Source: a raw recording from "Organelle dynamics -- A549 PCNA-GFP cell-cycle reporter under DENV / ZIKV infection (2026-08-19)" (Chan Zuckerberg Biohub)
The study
Live human A549 lung adenocarcinoma cells, endogenously tagged with PCNA-GFP, were left uninfected or infected with Dengue or Zika virus at MOI 5 (70,000 cells seeded per well) and imaged in 3D on the mantis label-free and light-sheet microscope. The collection has 25 fields per condition, one well each.

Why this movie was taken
It is one field of the uninfected control well, B2, for comparison with the infected wells. Nobody chose it for what it shows, and it may be uneventful. Left: fluorescence, white = PCNA, a reporter of DNA replication foci in S phase. Right: label-free phase of the same field, one plane. There are 67 frames, 30 min apart, from 5 h to 38 h after the other wells were infected; 0.227 µm per pixel. Fluorescence is a projection that may not span the cells' whole depth, reduced in size and shown at gamma 0.55 with fixed contrast; the brightest parts can saturate. Bleaching, drift and focus were not corrected. No channel reports infection, and the virtual-stain channels are not shown. Fields of one well can overlap, so they are not independent replicates.

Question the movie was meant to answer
How do PCNA signal, nuclei and cell appearance behave over time in cells given no virus?

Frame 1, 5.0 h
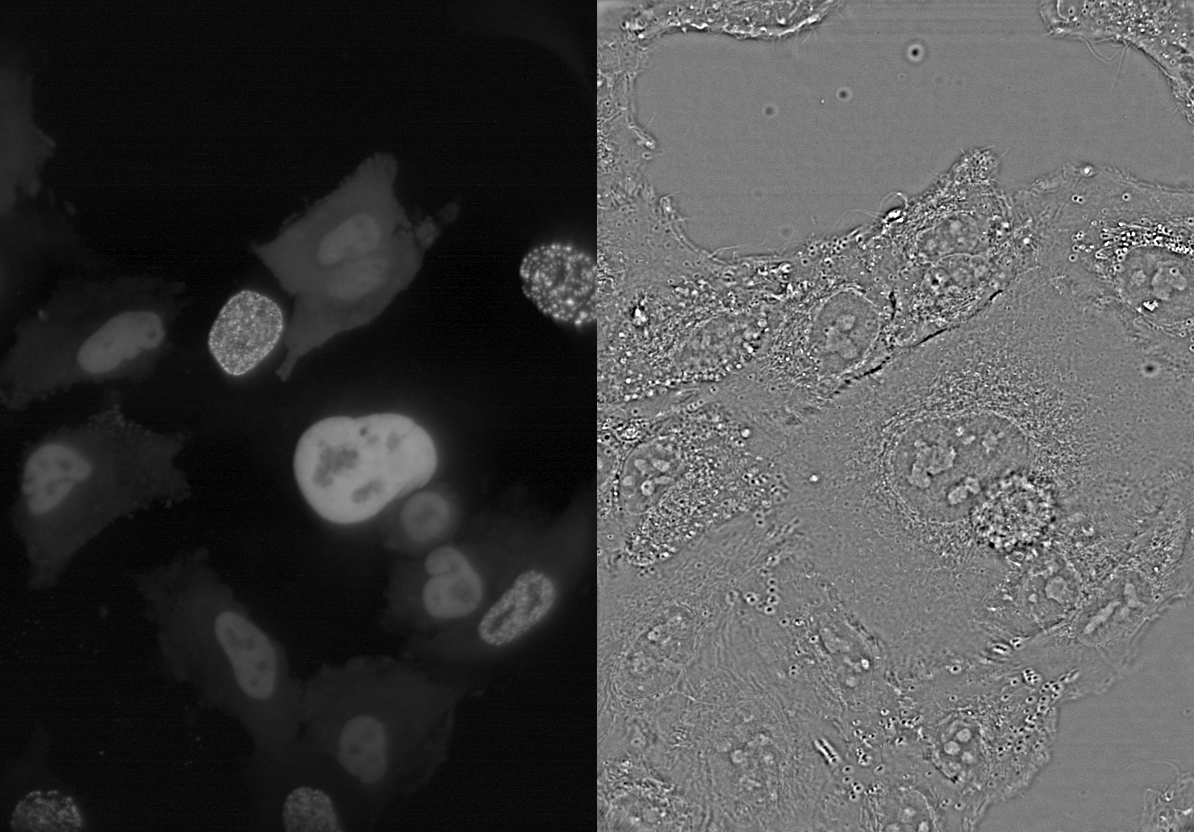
These A549 cells are cycling without synchrony, and PCNA lets us read where each one stands. PCNA is the sliding clamp that holds DNA polymerase on its template. In S phase it gathers at replication sites as foci, while outside S phase it is mostly diffuse and excluded from nucleoli. In other mammalian cells, foci start fine and numerous, shift toward the nuclear and nucleolar edges, then become fewer and coarser as heterochromatin replicates late (PMC3447815).

At least five nuclei are replicating now. One above the centre has fine foci and a bright rim, suggesting mid S; the one at the right edge has large, separate foci, suggesting later S. Several cells have dim, even nuclei with PCNA also in the cytoplasm, probably G1 or quiescent. One of these bodies appears to hold two nuclei, either a binucleate cell or closely apposed daughters.

The giant, lobed central nucleus holds abundant PCNA without foci, so it is not visibly replicating; its size suggests polyploidy, and G2 is possible. The granular, rounded body beside it, with a small dim nucleus, may be a stressed cell or one respreading after a recent mitosis.

The sheet still has open space to grow into. This uninfected field sets the baseline for cycling, division and spontaneous death.

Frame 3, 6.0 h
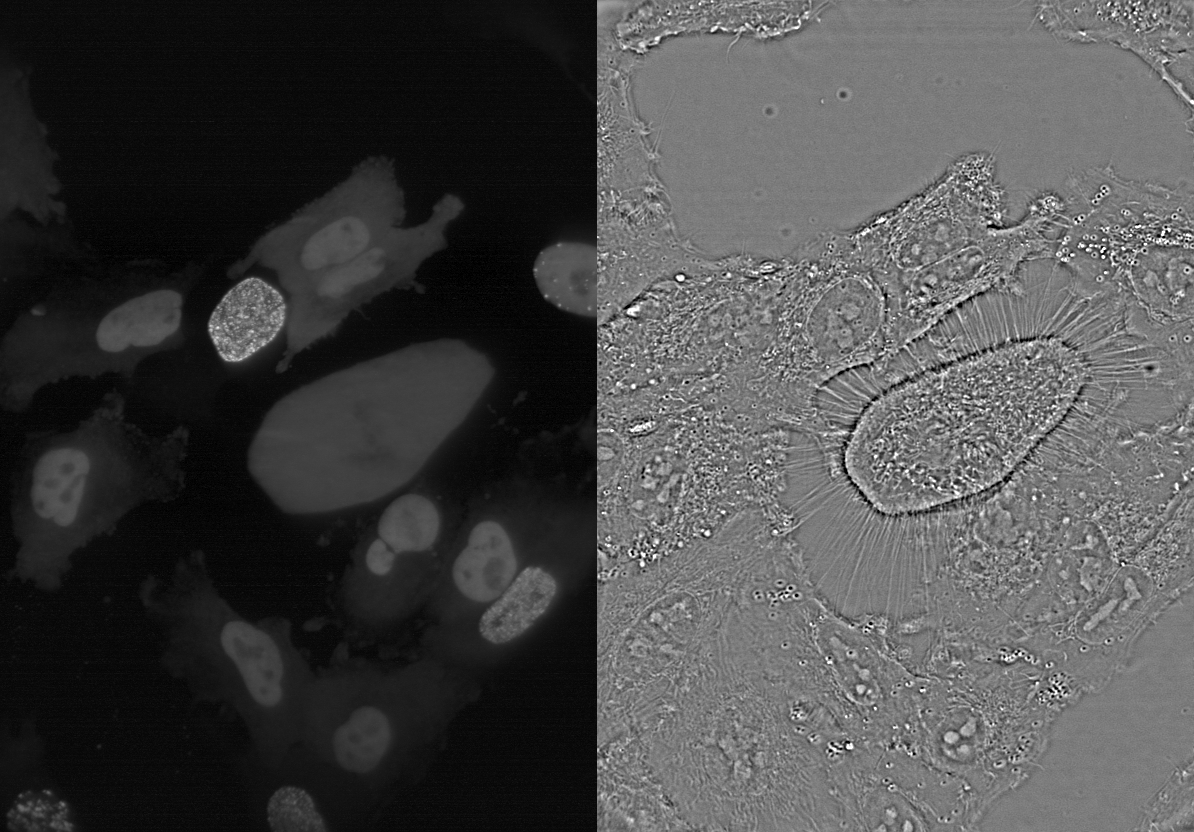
The giant central cell has entered mitosis, which confirms G2 as the right reading of its bright, focus-free nucleus. Between 5.5 and 6.0 h its nuclear envelope broke down, so PCNA spilled out and now fills the whole cell evenly and dimly. The faint darker, branched zone in the middle is probably condensed chromosomes excluding PCNA; its irregular shape fits chromosomes not yet aligned on a plate, as in prometaphase. The cell has also pulled in its broad margin, leaving radiating retraction fibres that, in other cells, stay tied to old adhesion sites and guide spindle orientation and respreading.

The nucleus at the right edge is finishing S phase: its many coarse foci at 5.5 h have dwindled to a few small peripheral dots in a diffuse PCNA background. The mid-S nucleus is still replicating.

The granular body beside the giant cell has flattened and spread, and its nucleus is larger and richer in PCNA, with a smaller nuclear body or lobe beside it. That argues against a dying cell and fits one respreading and refilling its nucleus, possibly after a recent division that the movie did not catch.

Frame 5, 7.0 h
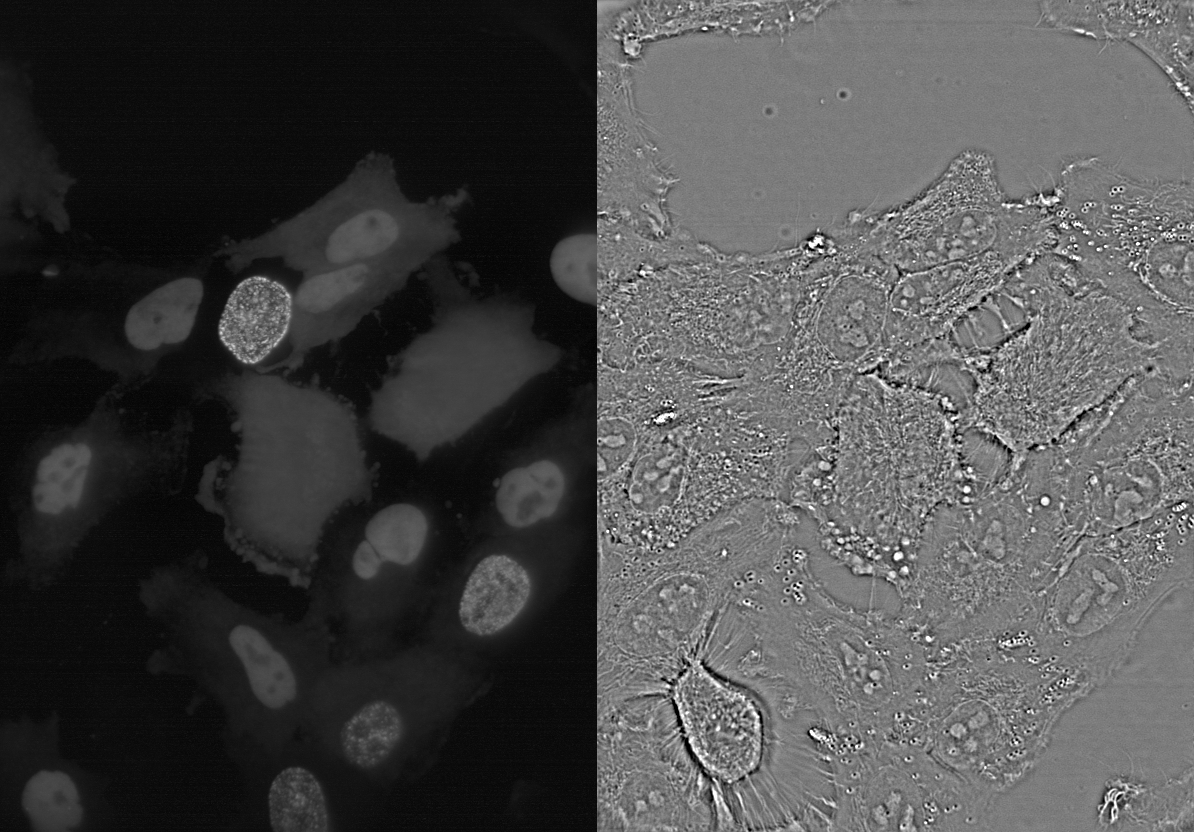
The giant cell has divided in two within about an hour of envelope breakdown. At 6.5 h it was a sphere with a single straight bar excluding PCNA, best read as a metaphase plate seen edge-on. The division was bipolar, into two similar-sized daughters lying on either side of the former plate. They are already respreading over the mother's old footprint, one with a blebbing edge. PCNA still fills each whole cell, so the new nuclei have not visibly concentrated it yet.

Other cells crossed S-phase boundaries. Foci appeared in a formerly even nucleus low in the field, marking replication onset, while the right-edge nucleus and a lower-left one lost theirs, consistent with entry into G2.

A lower-left cell has pulled in its margin onto retraction fibres, probably entering mitosis. It has almost no PCNA signal, so some cells apparently lack detectable tag, and fluorescence alone undercounts cycling cells.

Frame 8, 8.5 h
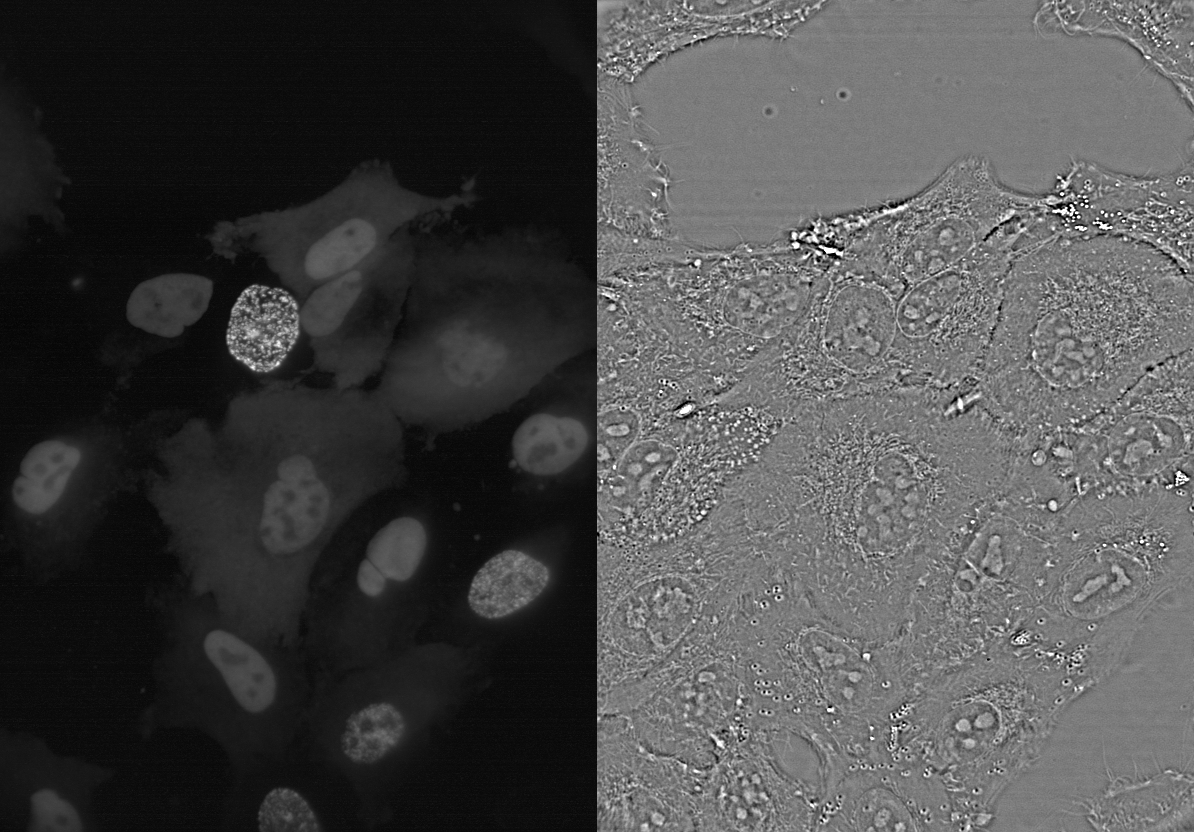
The giant cell's two daughters have left mitosis and are rebuilding G1 nuclei. By 7.5 h each had a nucleus richer in PCNA than its cytoplasm, so the envelopes had probably resealed and import resumed within about 30 min. The lower daughter's nucleus has since sharpened into a lobed form with many PCNA-poor patches that match nucleoli in phase; its sister concentrates PCNA less clearly, which could partly be focus. Much PCNA remains cytoplasmic, and neither nucleus has foci. Both cells flattened rapidly and closed most of the gaps around them, which also thins and dims the cytoplasm. A dense rod between them could be a midbody remnant.

The mid-S nucleus has advanced: its fine foci have merged into, or been replaced by, larger, brighter clusters separated by dark gaps, as replication sites shift.

The PCNA-poor rounded cell elongated, then respread by 8.0 h. It probably divided, although I cannot identify its daughters with confidence.

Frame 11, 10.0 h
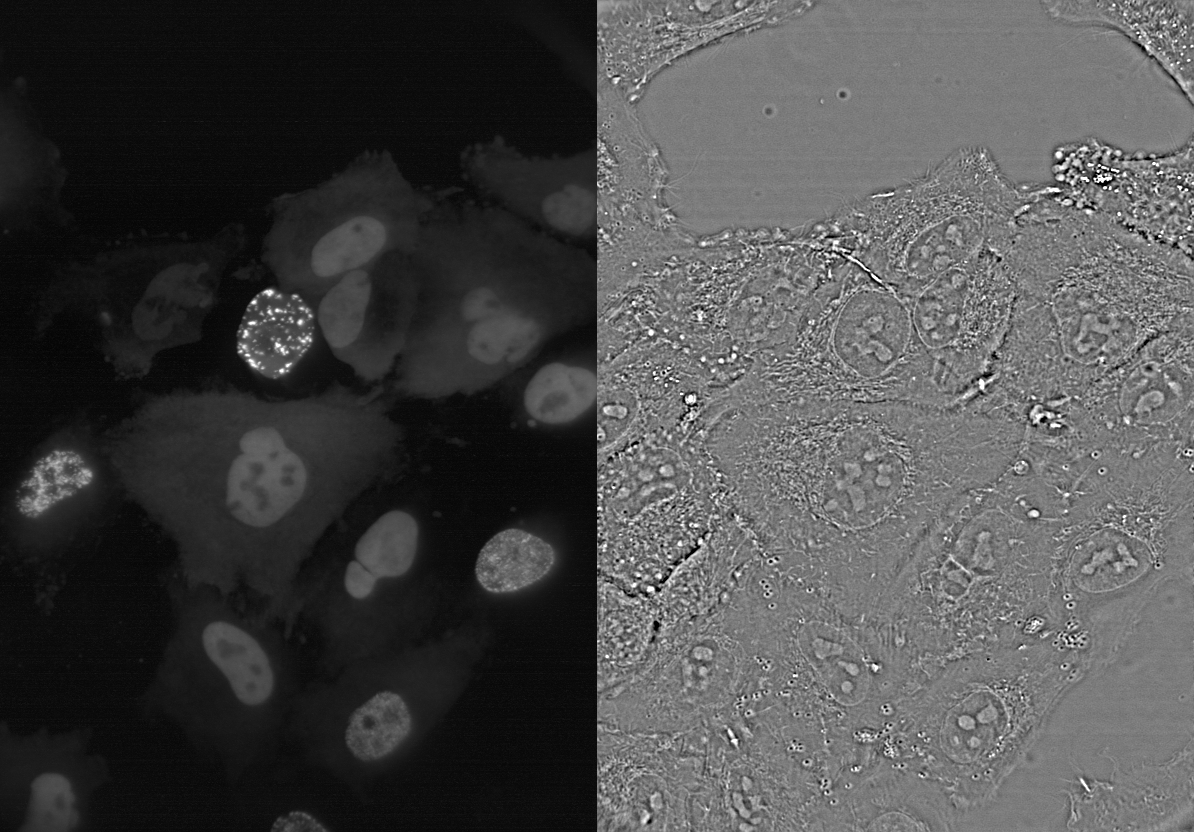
The mid-S nucleus above the centre has moved into late S. By 10.0 h its crowded clusters have thinned to fewer, bright foci along the nuclear edge and around dark interior regions, with a PCNA-diffuse centre. Heterochromatin there is probably replicating last.

PCNA in the left-edge nucleus switched from diffuse to bright, coarse foci between 9.0 and 9.5 h. That marks loading onto chromatin, but early S usually looks finer, so clustered first origins, a brief undersampled early phase or damage-related synthesis remain possible. The lower nucleus that began S now has finer, more widespread foci.

The upper-left nucleus lost much of its PCNA between 9.0 and 10.0 h while its still-flat cytoplasm gained some, and a small bud appeared at one end as this happened. Its nucleoli persist and the cell has not rounded, so interphase envelope rupture at the bud fits better than mitosis.

The right-edge cell that lost its foci by 7.0 h left the view, and at 9.5 h a contracted cell there held PCNA throughout; by 10.0 h it was respreading around a re-forming nucleus. It is probably a daughter of that cell, implying a G2 of 2.5 to 3 h. The giant cell's daughters continue importing PCNA, without foci, consistent with G1. At the lower left, a cell without detectable PCNA contracted by 9.5 h, possibly for mitosis.

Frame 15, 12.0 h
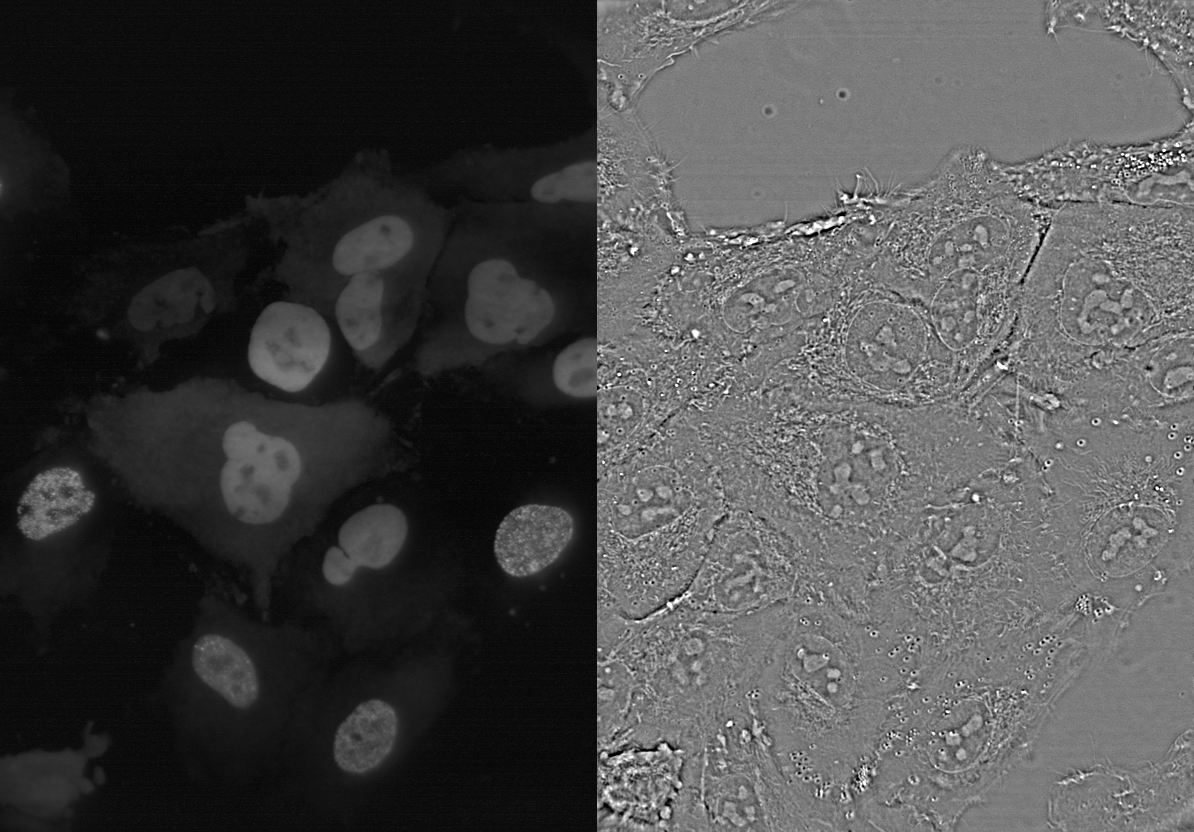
The nucleus above the centre has finished replicating and entered a G2-like state. Between 10.0 and 10.5 h nearly all its bright foci vanished, leaving a few peripheral dots that had gone by 12.0 h, while the diffuse PCNA around its nucleoli brightened. The last forks probably finished and the clamps were unloaded into the soluble pool; in other cells the ATAD5 complex does this (PMC6546911).

Another cell has crossed the opposite boundary: an elongated lower-left nucleus, even until 11.5 h, now carries fine foci, marking S-phase entry. The left-edge nucleus's coarse foci have become smaller and more numerous.

At the lower-left corner, the cell that lost its foci by 7.0 h rounded by 11.0 h with PCNA throughout it, so its G2 lasted nearly 4 h. It then became pinched, blebbing and textured in phase. Division is likely, but the field edge hides the outcome.

The upper-left cell still has not rounded and keeps its nucleoli, and its nucleus, bud included, is slightly clearer again. Slow re-import supports interphase envelope rupture followed by repair. The giant cell's upper daughter continues enlarging and brightening its nucleus, without foci.

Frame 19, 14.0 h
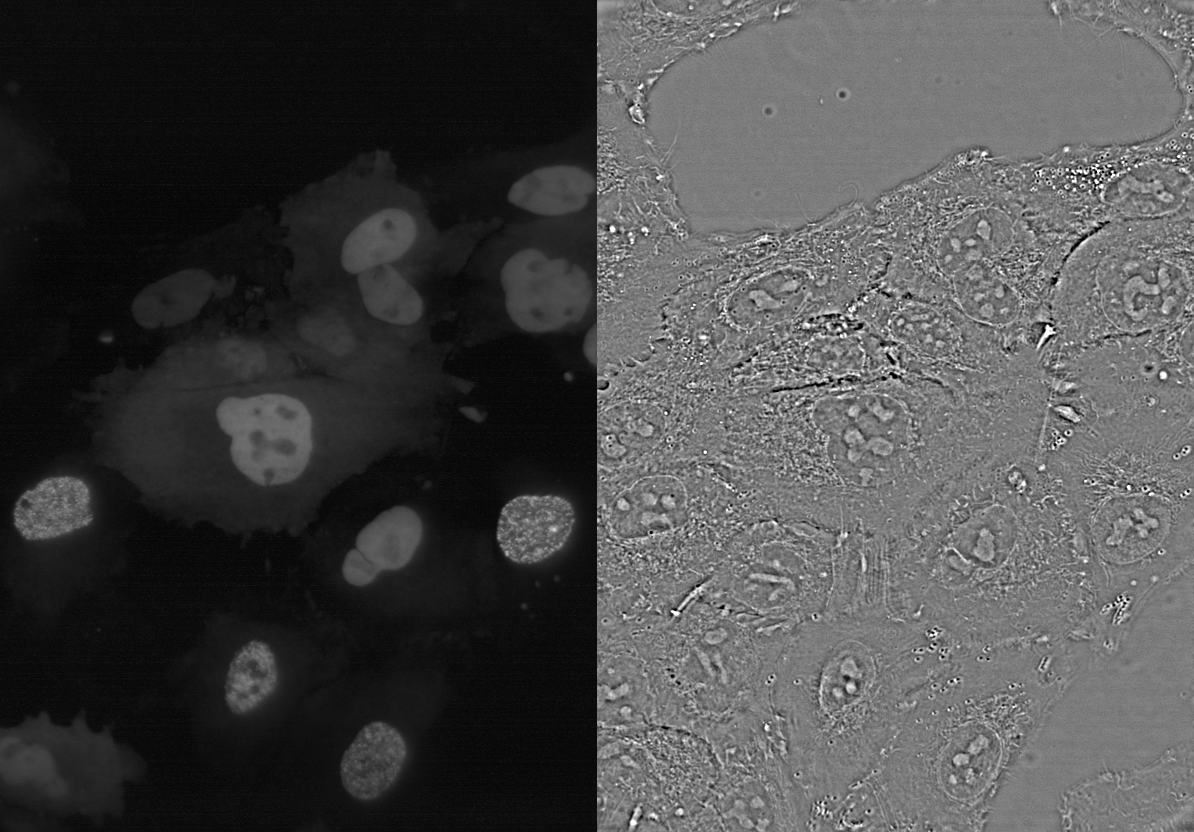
The late-S cell above the centre has now divided, confirming that its loss of foci marked passage into G2. At 12.5 h its PCNA turned mottled, as expected if condensing chromosomes were excluding it. By 13.0 h the envelope had broken down and the cell had rounded, with PCNA spread dimly through it and a faint dark band, probably the metaphase plate. By 13.5 h two daughters lay either side, and by 14.0 h each had a dim nucleus re-emerging above the cytoplasm as import resumed. Bright foci disappeared by 10.5 h, so G2 lasted roughly 2 to 2.5 h, less if the last dots were still replicating. The dimming needs only dilution, not PCNA loss.

The lower-left nucleus that began S at 12.0 h already has coarse clusters by 12.5 h, resembling the left-edge nucleus; clustered early replication or undetected earlier synthesis could explain both.

The lower-left corner cell is respreading, with a nucleus reforming, strengthening the case for mitosis there. The central lobed nucleus remains free of foci.

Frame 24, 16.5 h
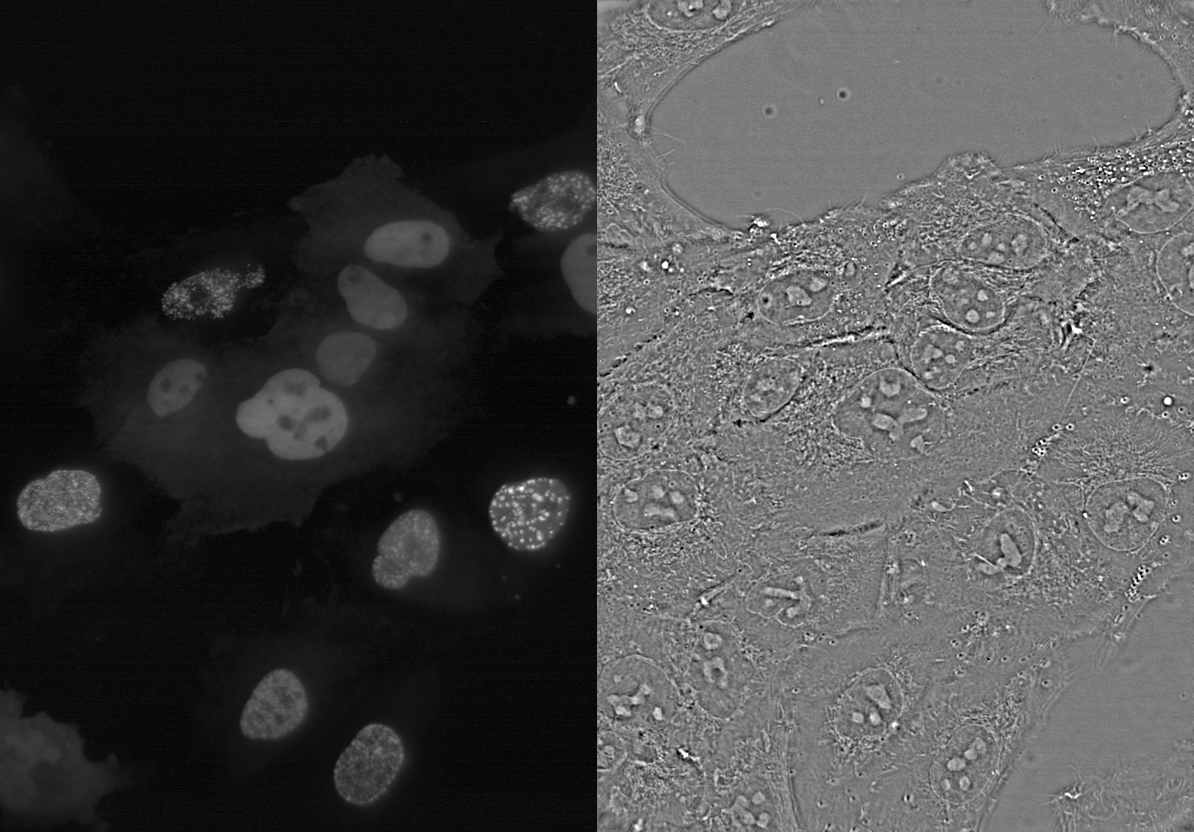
Three more cells have begun replicating. PCNA in the upper-right nucleus was even until 15.5 h and in clustered foci by 16.0 h. This is the nucleus that re-formed after mitosis at 9.5 to 10.0 h, so its G1 took only about 6.5 h. The dim upper-left nucleus, the one that leaked PCNA at 10.0 h, showed a few faint dots at 15.5 h and clear foci by 16.0 h, in its bud as well as its body; the apparent rupture did not prevent S phase, and the bud contains replicating DNA. The lower-central nucleus followed at 16.5 h, with fine foci in both its main body and its side lobe, so the lobe apparently receives the same S-phase signal.

The upper-right nucleus, like two earlier ones, showed coarse foci from the first S-phase frame, while the lower-left cluster-bearing nucleus has since become finer. The left-edge nucleus went the same way, so this looks like a recurring early pattern here, making isolated damage a weaker explanation; what groups the early sites is unknown.

The nucleus near the right edge entered late S: its crowded foci thinned into fewer, larger, separate ones, probably heterochromatin domains. The lowest nucleus has carried foci since 7.0 h, so its S phase exceeds nine hours.

The newest daughters have refilled their nuclei with PCNA, and the central lobed nucleus still has no foci, consistent with G1.

